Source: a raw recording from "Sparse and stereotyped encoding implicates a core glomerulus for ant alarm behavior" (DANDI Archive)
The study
The authors image odour-evoked calcium responses in the antennal lobe, the brain's first smell centre, of living clonal raider ants (Ooceraea biroi). They ask how alarm pheromones are represented across its glomeruli and how alike this is between individuals.

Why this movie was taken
It is one of many trials in the unilateral alarm pheromone set, in which ants received alarm pheromones, with general odorants and paraffin oil (negative control) also used in the dataset. Here an adult worker (98-104 days) receives 0.75% 4-methyl-3-heptanone, an alarm pheromone, from 2.3 to 7.3 s. GCaMP6s in olfactory sensory neuron axons brightens as calcium rises. Right antennal lobe; nominally up is lateral, right is anterior, but the picture may be rotated or mirrored. Left: fluorescence. Right: rise over the first two volumes, black 0% or less to white +150%; falls are not shown. Each frame is a maximum projection of 8 of 33 planes (35-140 µm deep), so depth is lost. 40 volumes, about 1.2 s apart, 0-47.18 s; 0.385 µm per pixel. Sideways movement was corrected per plane; depth drift and bleaching were not. Movement or drift can cause speckle, patches or bright edges at right. The trial was not selected and may be uneventful.

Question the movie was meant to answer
Does calcium in the antennal lobe change around the odour presentation and, if so, where, when and for how long?

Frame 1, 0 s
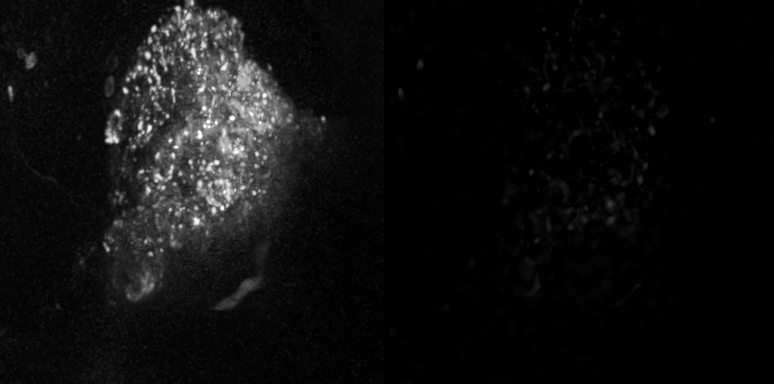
The antennal lobe is at rest before the odour arrives, and its sensory axons show only baseline GCaMP6s fluorescence. These axons come from olfactory sensory neurons in the antenna. In insects generally, each neuron expresses mainly one odorant receptor with the co-receptor Orco, and neurons sharing a receptor converge on the same glomerulus; clonal raider ants have about 500. When an odorant opens the receptor channels, spikes travel to the axon terminals, voltage-gated calcium channels open, and the terminals release transmitter, probably acetylcholine, onto projection neurons and local interneurons. GCaMP6s therefore reports sensory input to each glomerulus, not the lobe's output.

Here the labelled axons fill a dense lobe of small puncta with several rounder, glomerulus-sized patches, and the projection overlays glomeruli from different depths. Some very bright puncta may be axon swellings or autofluorescent granules in this old worker, so resting brightness alone does not show activity. The rise map holds only faint, scattered flecks and arcs, with no glomerulus filled; since this volume is itself part of the baseline, these are probably noise or slight movement.

From 2.3 s, 4-methyl-3-heptanone will test whether an alarm signal recruits a few dedicated glomeruli, many, or none detectably.

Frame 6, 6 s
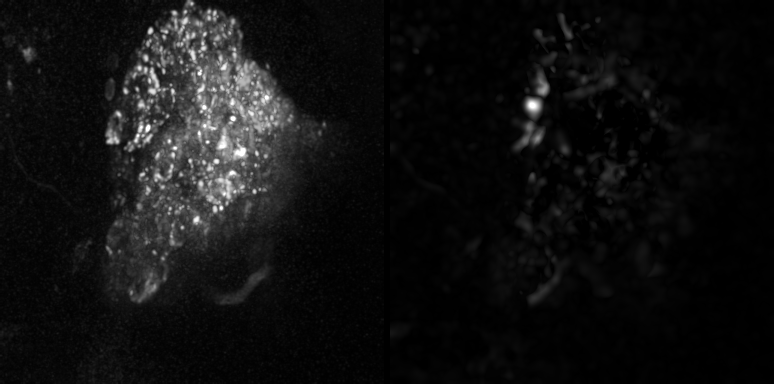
The first candidate odour response is local: during the pulse, calcium signal rises strongly in a small cluster along the nominally posterior edge of the antennal lobe, while most of the lobe shows only weak speckle. Two sites behave differently. Medially, patches appear around odour onset, weaken at 4 s, strengthen at 5 s and partly fade by 6 s. Just lateral to them, a faint patch stays in one place at 4 and 5 s, then by 6 s becomes a compact round spot about 5 µm across, the strongest rise in the lobe. Brightening in place suits one class of sensory neurons filling its terminals with calcium in one glomerulus. In this species, alarm pheromones excite only a few of the roughly 500 glomeruli [PMC11265976].

Movement remains a serious alternative. The axon puncta already shifted between the two baseline volumes, before any odour, and the medial patches flicker over slanted puncta that change shape. By 6 s the elongated structure outside the lobe has also changed shape, so the tissue has probably shifted in depth again. A spot that outlasts the shift and then declines smoothly would favour activation.

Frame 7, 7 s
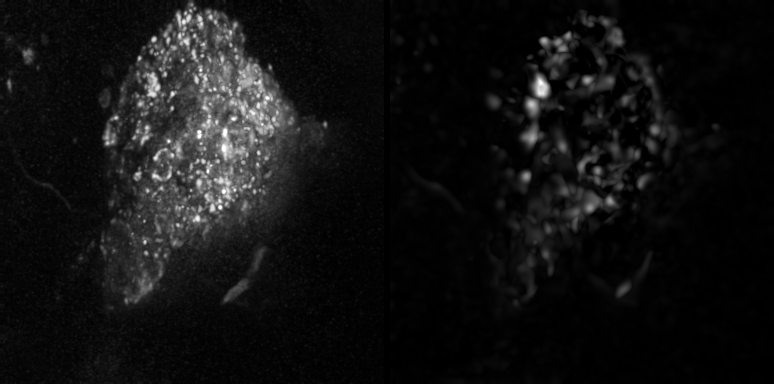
As the odour pulse ends, the round posterior spot stays in place and dims only moderately, although the antennal lobe moves sharply around it. A signal that survives such a shift modestly favours continued pheromone-driven input to one glomerulus, probably with calcium still clearing from its terminals.

The most lateral patch is now the brightest, but it is less convincing. It overlies a compact, glomerulus-sized clump of axon puncta that was not evident at 6 s, so its rise probably comes at least partly from axons entering the imaged planes. The medial patch persists over puncta that have also changed. The ring-like outline at the posterior edge has gone, another is clear deeper inside the lobe, and the structure outside has changed shape again. The new rises scattered across the lobe, mostly flecks and arcs rather than filled glomeruli, are therefore better explained by displaced puncta than by broad recruitment. Muscle contraction or haemolymph pumping could move the brain, perhaps as the ant reacts to the odour.

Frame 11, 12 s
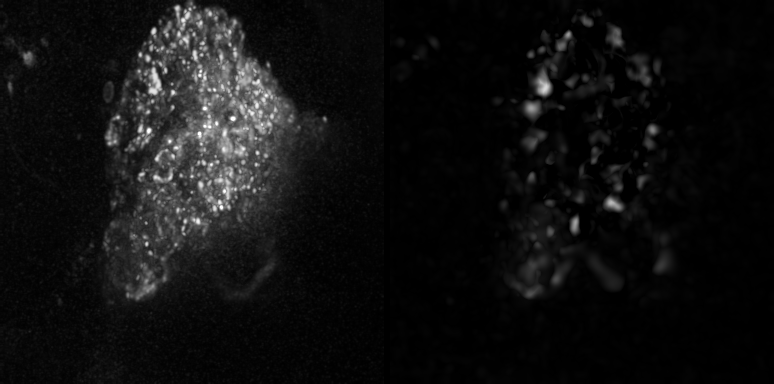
The round posterior spot outlasts the odour and declines gradually in place, reaching about half its 6 s strength by 11–12 s, almost 5 s after the pulse ended. Its two neighbours behave differently: the lateral patch fluctuates without a clear trend until it dims at 12 s, and the medial patch loses most of its signal then. A smooth decline is what falling calcium would produce. Lingering 4-methyl-3-heptanone, receptors that close slowly and GCaMP6s decay could each stretch it over several seconds.

The tissue is still displaced, so persistence alone is weak evidence. The elongated structure outside the lobe bends into a new shape by 8 s and also reads as a lasting rise, although it is not glomerular. The ring-like outline inside the lobe also remains. At 12 s scattered flecks across the lobe fade as the brain apparently shifts again. The lateral and medial patches dim with them, but the round spot barely changes, so it follows this movement less closely than they do.

Two small spots near the medial-anterior edge, one appearing at 8 s after the odour, stay bright at 12 s; their timing and size suit displaced puncta better than new input.

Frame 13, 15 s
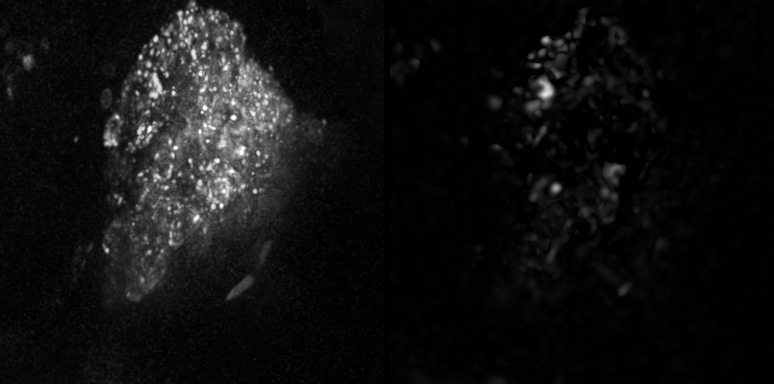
The antennal lobe settles part of the way back toward its starting position, and as it does, the posterior patches separate further. The ring-like outline inside the lobe is gone by 15 s, the structure outside has straightened and its apparent rise has mostly faded, and flecks across the lobe have dimmed. The round spot, now the weaker neighbour of the lateral patch, fades to roughly a third of its 6 s strength without changing place, almost 8 s after the odour. This slow decline continues through another shift, which supports calcium clearing from the terminals of one glomerulus.

The most lateral patch, over the compact axon clump, remains strong, but it does not simply decay: it brightens again at 13 s, then becomes crescent-shaped, so tissue position probably shapes much of its signal. The medial patch shrinks to a thin streak by 15 s, making its earlier persistence less convincing. The two small medial-anterior spots also fail to hold their positions and new ones appear deeper in the lobe, supporting displaced puncta over delayed input.

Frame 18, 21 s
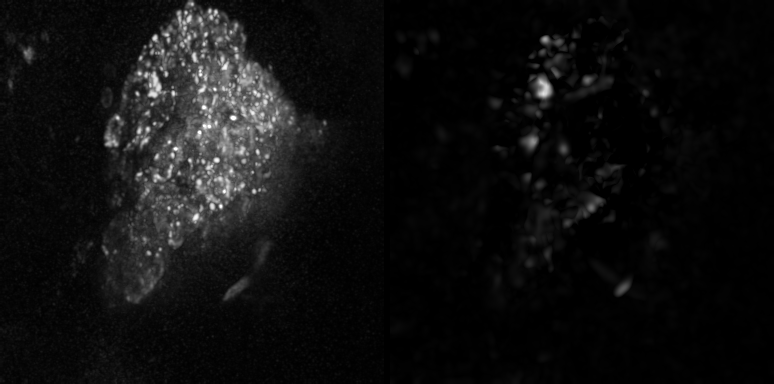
The antennal lobe shows no clear new odour response, and the round posterior spot fades to about a tenth of its peak by 21 s, while the lateral patch beside it stays raised. The tissue looks closely alike at 16 and 21 s. Between these volumes the lateral patch is at least as bright, whereas the round spot falls to about a third. Movement should affect such close neighbours together, so the round spot's decline is better explained by falling calcium in one glomerulus, with the lateral patch probably reflecting a lasting mismatch with the baseline tissue. The lateral patch also dims at 18–19 s and recovers by 21 s, as a position-dependent signal would.

Elsewhere the axons shift between slightly different imaged depths. Small bright spots and streaks deeper in the lobe present at 15 s and 17–19 s are missing at 16 and 21 s, when another set returns. That alternation suits repeated brain movement, perhaps from breathing, haemolymph pumping or muscle. At 18 s a faint rise spreads over much of the lobe for one volume as the structure outside dims, so movement probably explains this too.

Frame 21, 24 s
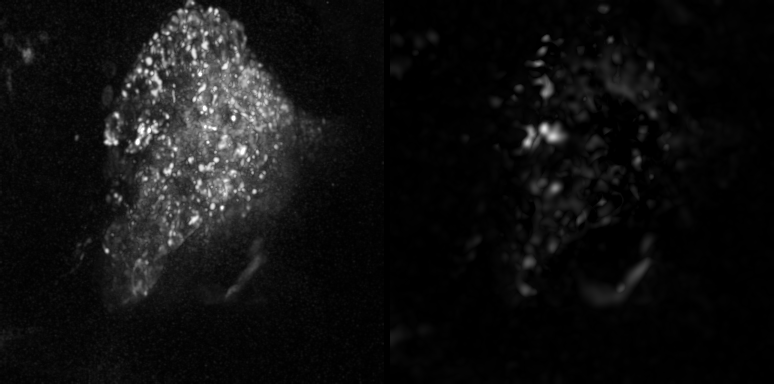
The antennal lobe moves abruptly again at 24 s, and bright patches appear near the earlier medial patch of the posterior cluster, almost 17 s after the odour ended. At the same moment, the structure outside the lobe lengthens and gains a faint arc, while flecks spread across the lobe. The patches overlie a clump of bright axon puncta that also shows at 22 s but is less evident at 23 s. Axons moving in and out of the imaged depths explain this alternation better than delayed pheromone input, though a spontaneous burst of activity cannot be excluded.

The lateral patch stays strong through 23 s, then shrinks and dims as its axon clump changes shape with the movement. Calcium clearance alone would not rearrange the puncta, so its persistence probably depends largely on tissue position. The new patches resemble the medial ones at 5 s and are stronger, so those are no longer good evidence for an odour response. The round spot is different: only a trace remains at 22–23 s, and it is gone at 24 s.

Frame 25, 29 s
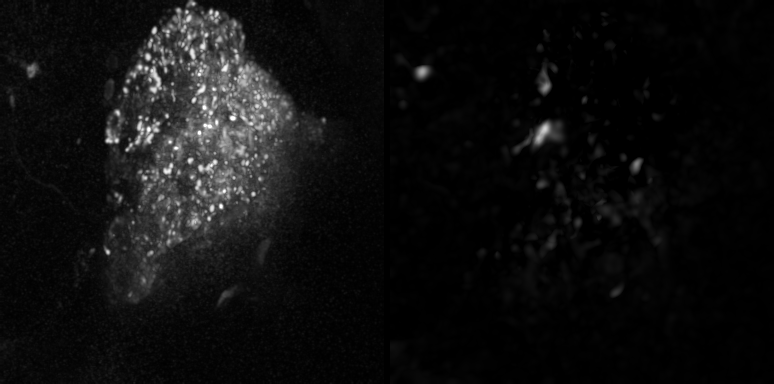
The antennal lobe stays displaced until 28 s, then jumps to another position at 29 s, more than 20 s after the odour ended. Through 28 s the medial patches of the posterior cluster hold their places and brightness, while the structure outside the lobe stays long with its faint arc. At 29 s this structure becomes two short pieces, the patches shrink to an oblique streak, and most flecks fade. An isolated object outside the lobe also shifts, producing a bright rise that cannot be glomerular input.

The lateral patch breaks into small spots by 25 s, is weak at 27 s and becomes compact again at 29 s. A spot on the anterior side is strong at 25 and 28 s but weaker between. Such recurrence suggests that the brain revisits a few positions, so even signals stable for several volumes can reflect tissue position. The round spot seen during the pulse does not return in any of these positions, which keeps it apart from the patches that come and go with movement.

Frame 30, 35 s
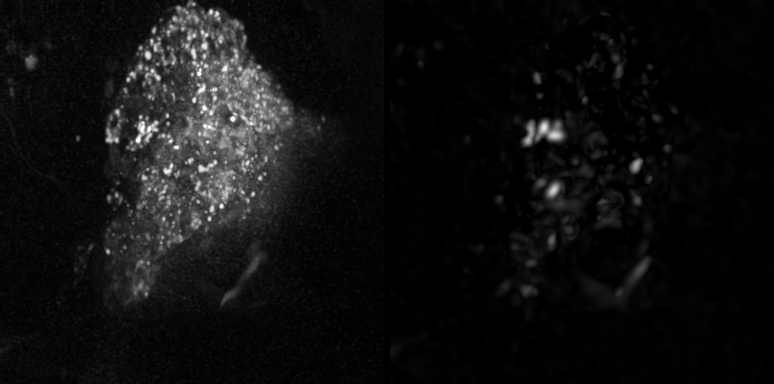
The antennal lobe keeps shifting through the imaged depths and shows no clear new odour response, almost 28 s after the pulse. The structure outside the lobe lengthens at 30 s, bends and fades by 33 s, splits at 34 s much as at 29 s, then lengthens again at 35 s. This recurrence supports repeated movement, perhaps haemolymph pumping or muscle contraction, though sampling is too slow to establish a rhythm.

The medial patches of the posterior cluster broaden at 30 s, shrink to an oblique streak by 33 s, then return as a strong row at 34 and 35 s. Their axon puncta change from slanted streaks to a compact clump, which calcium alone would not cause. The row holds while the outside structure changes, but the lobe's own puncta barely move between those volumes, so tissue position can still explain it. At 34 s the lobe also sits much as it did at 5 s, during the pulse. The medial row is stronger now, without odour, so its 5 s rise needs no pheromone; the round spot, faintly raised at 5 s, is absent. The lateral patch fades to small spots by 35 s, further weakening the idea of sustained pheromone input there.

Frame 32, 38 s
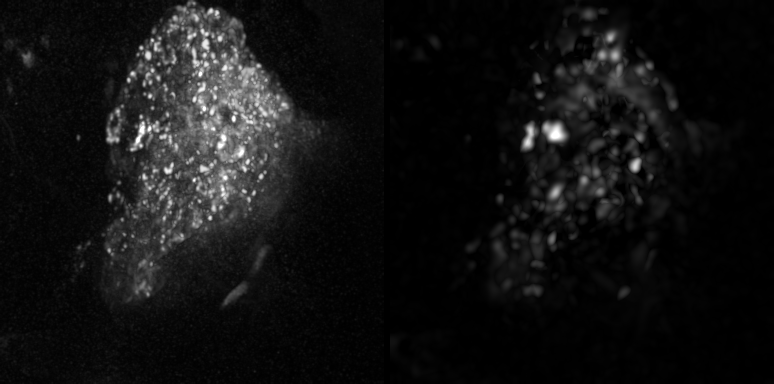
The antennal lobe briefly returns close to its baseline position at 36 s, then is displaced again by 38 s, about 30 s after the odour ended. At 36 s most flecks fade, the structure outside loses its apparent rise, and the spot on the anterior side disappears. At 38 s this spot returns in the same place, puncta rearrange across the lobe, and the outside structure becomes two joined pieces. Such widespread loss and recovery between consecutive volumes suits tissue moving between depths better than terminals clearing and refilling with calcium.

The posterior row shrinks to two slanted streaks at 36 s, then regroups into two strong patches. Because the streaks survive the lobe's closest match to baseline, some local calcium rise remains possible, though small local deformation could leave the same residue. A faint, more continuous rise also spans the lateral and anterior lobe at 38 s. Spontaneous input could contribute, but its onset with the displacement makes movement likelier, as at 18 s.

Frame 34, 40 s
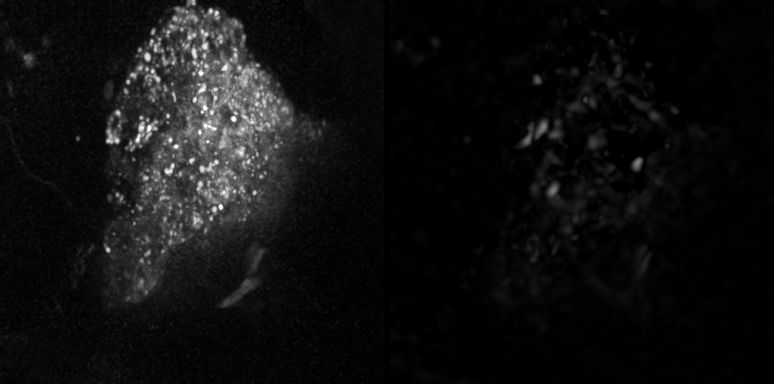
The antennal lobe holds its displaced position through 39 s, then returns close to baseline at 40 s, almost 33 s after the odour ended. The two strong posterior patches and the faint lateral-anterior rise barely change at 39 s, then both drop within a single volume. Calcium clearance and GCaMP6s decay would probably be slower and would leave the axon puncta in place. Instead, puncta rearrange across the lobe, the outside structure lengthens and rejoins, and a thin fibre, perhaps a neurite or tracheal branch, comes into view beyond the posterior edge. This strengthens the movement explanation for the broad rise at 38 s.

The posterior patches again become slanted streaks, as at 36 s. That recurrence suggests their shape follows tissue position, so the 36 s note gave their survival slightly too much weight as possible calcium. The anterior spot dims but persists here, unlike at 36 s, so the two returns are not identical, and weak local activity cannot be excluded.

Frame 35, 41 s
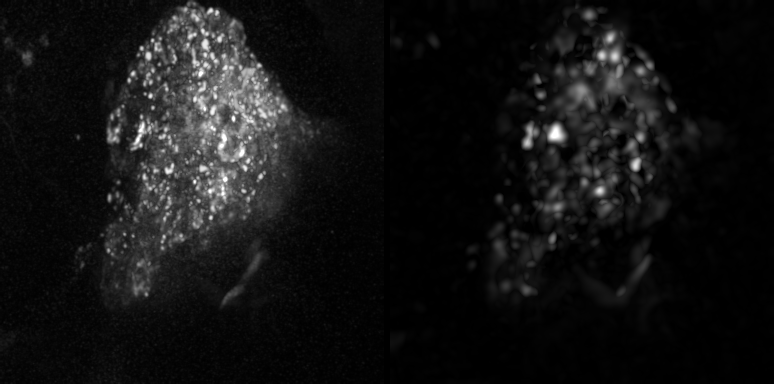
The antennal lobe is displaced again at 41 s, and apparent calcium rises spread across most of it within one volume, almost 34 s after the pheromone ended. Puncta rearrange throughout, the structure outside straightens into one thin piece, and the fibre beyond the posterior edge disappears. The axon puncta closely match those at 38 and 39 s, including a ring-like outline on the anterior side that was lost at 40 s. The brain has therefore returned to the position it held two volumes earlier. This is not the position at odour offset: the puncta barely resemble those of 7–12 s, and the ring seen then lay about 25 µm away. The present pattern therefore cannot show what movement alone did at 7 s.

The strongest rise is a compact spot just anterior to the slanted posterior streaks, where a strong patch stood at 38 and 39 s and only a weak one at 40 s. No equally prominent axon clump underlies it, so dim baseline tissue may exaggerate its percentage. The lateral lobe also brightens more diffusely. Spontaneous input could contribute to both, but their return with the displacement favours movement. The anterior spot persists in place and remains ambiguous.

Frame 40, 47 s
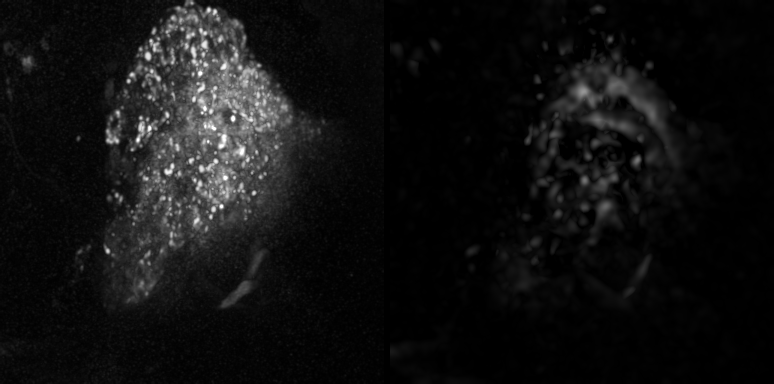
The antennal lobe holds its displaced position through 46 s, then returns near baseline at 47 s, almost 40 s after the odour ended. The compact rise anterior to the posterior streaks stays put for five volumes, dims only slightly, then is lost with the paired spots near the lateral tip. The ring-like outline fades too, and the fibre beyond the posterior edge reappears, so this abrupt loss suits tissue changing depth better than GCaMP6s decay.

What remains is a smooth, faint rise in bands across the lateral-anterior lobe, which fluctuates from 42 s and stands out at 47 s as the flecks fade. Because these bands are much weaker at 23 and 40 s, when the tissue looked similar, the 41 s note tied the diffuse rise too firmly to displacement. Weak spontaneous or slow input is possible, though residual depth mismatch could also produce such bands.

The most plausible pheromone response in this trial is the round posterior spot, which rose during the pulse, peaked at 6 s and declined until it was nearly gone by 21 s. It never recurred as the brain moved later, unlike the patches beside it. One trial cannot exclude spontaneous activity there, and movement could have hidden weak responses elsewhere; depth-corrected repeats against paraffin oil would be needed.

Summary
Olfactory sensory neurons carry odour signals from the antenna to glomeruli in the antennal lobe. When an odorant opens their receptors, calcium enters the axon terminals and GCaMP6s brightens, so this signal reports input to the lobe. At rest (0 s), these axons form a dense, punctate lobe with little apparent rise. During 4-methyl-3-heptanone delivery (2.3–7.3 s), small patches rose along the nominally posterior edge. One round spot, about 5 µm across, was faint at 4–5 s, peaked at 6 s, fell to about half by 11–12 s and to about a tenth by 21 s, always in the same place. The brain was also moving, already before the odour and strongly at 6–8 s. A lateral patch remained raised until about 23 s, and medial patches came and went, both following the position of the tissue. Strong medial patches returned at 24, 34–35 and 38 s, long after the odour. By 47 s the lobe was near its baseline position, and a faint, smooth rise crossed its lateral-anterior part.

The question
Calcium probably did rise around the odour, but in only one small site. The round posterior spot began by 4 s, peaked at 6 s and lasted roughly 15 s, fading gradually as the tissue shifted; when the lobe looked alike at 16 and 21 s, the spot had dimmed to a third while its lateral neighbour had not. This would fit input to one glomerulus, and sparse responses to alarm pheromones are known in this species [PMC11265976]. The link to the odour is less certain than the calcium rise: a second trial of the same odour in this ant showed little rise there, although its tissue was not closely matched. The lateral and medial patches are better explained by movement, and I saw no convincing lobe-wide response during the pulse. Because depth drift was uncorrected and falls were not displayed, weak excitation could be hidden and inhibition cannot be judged.

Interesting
First, the round spot fades over more than ten seconds after the odour ends. Lingering pheromone or slowly closing receptors could sustain it, or it could be a spontaneous event. In a trial of this ant with the related alarm compound 4-methyl-3-heptanol, a round, filled patch lies about 2 µm away and is already bright before the odour, so this may be a glomerulus with activity of its own. Confidence in a calcium rise is moderate, and in pheromone as its cause low. Repeats with paraffin oil, matched for depth, would test this.

Second, a smooth rise in lateral-anterior bands stands out at 47 s, with fainter versions at 18 s and from 38 s. Similar tissue positions at 23 and 40 s showed much less of it, so slow or spontaneous input is possible, but residual depth mismatch is not excluded. Depth-resolved registration with a calcium-insensitive red label would help.

Third, the brain repeatedly revisits similar positions. I am confident about the movement, but not its cause: haemolymph pumping, muscle contraction or an odour-evoked reaction are possible. Some shift preceded the odour, so odour cannot explain it all. Filming the antennae and abdomen while imaging faster would separate these.

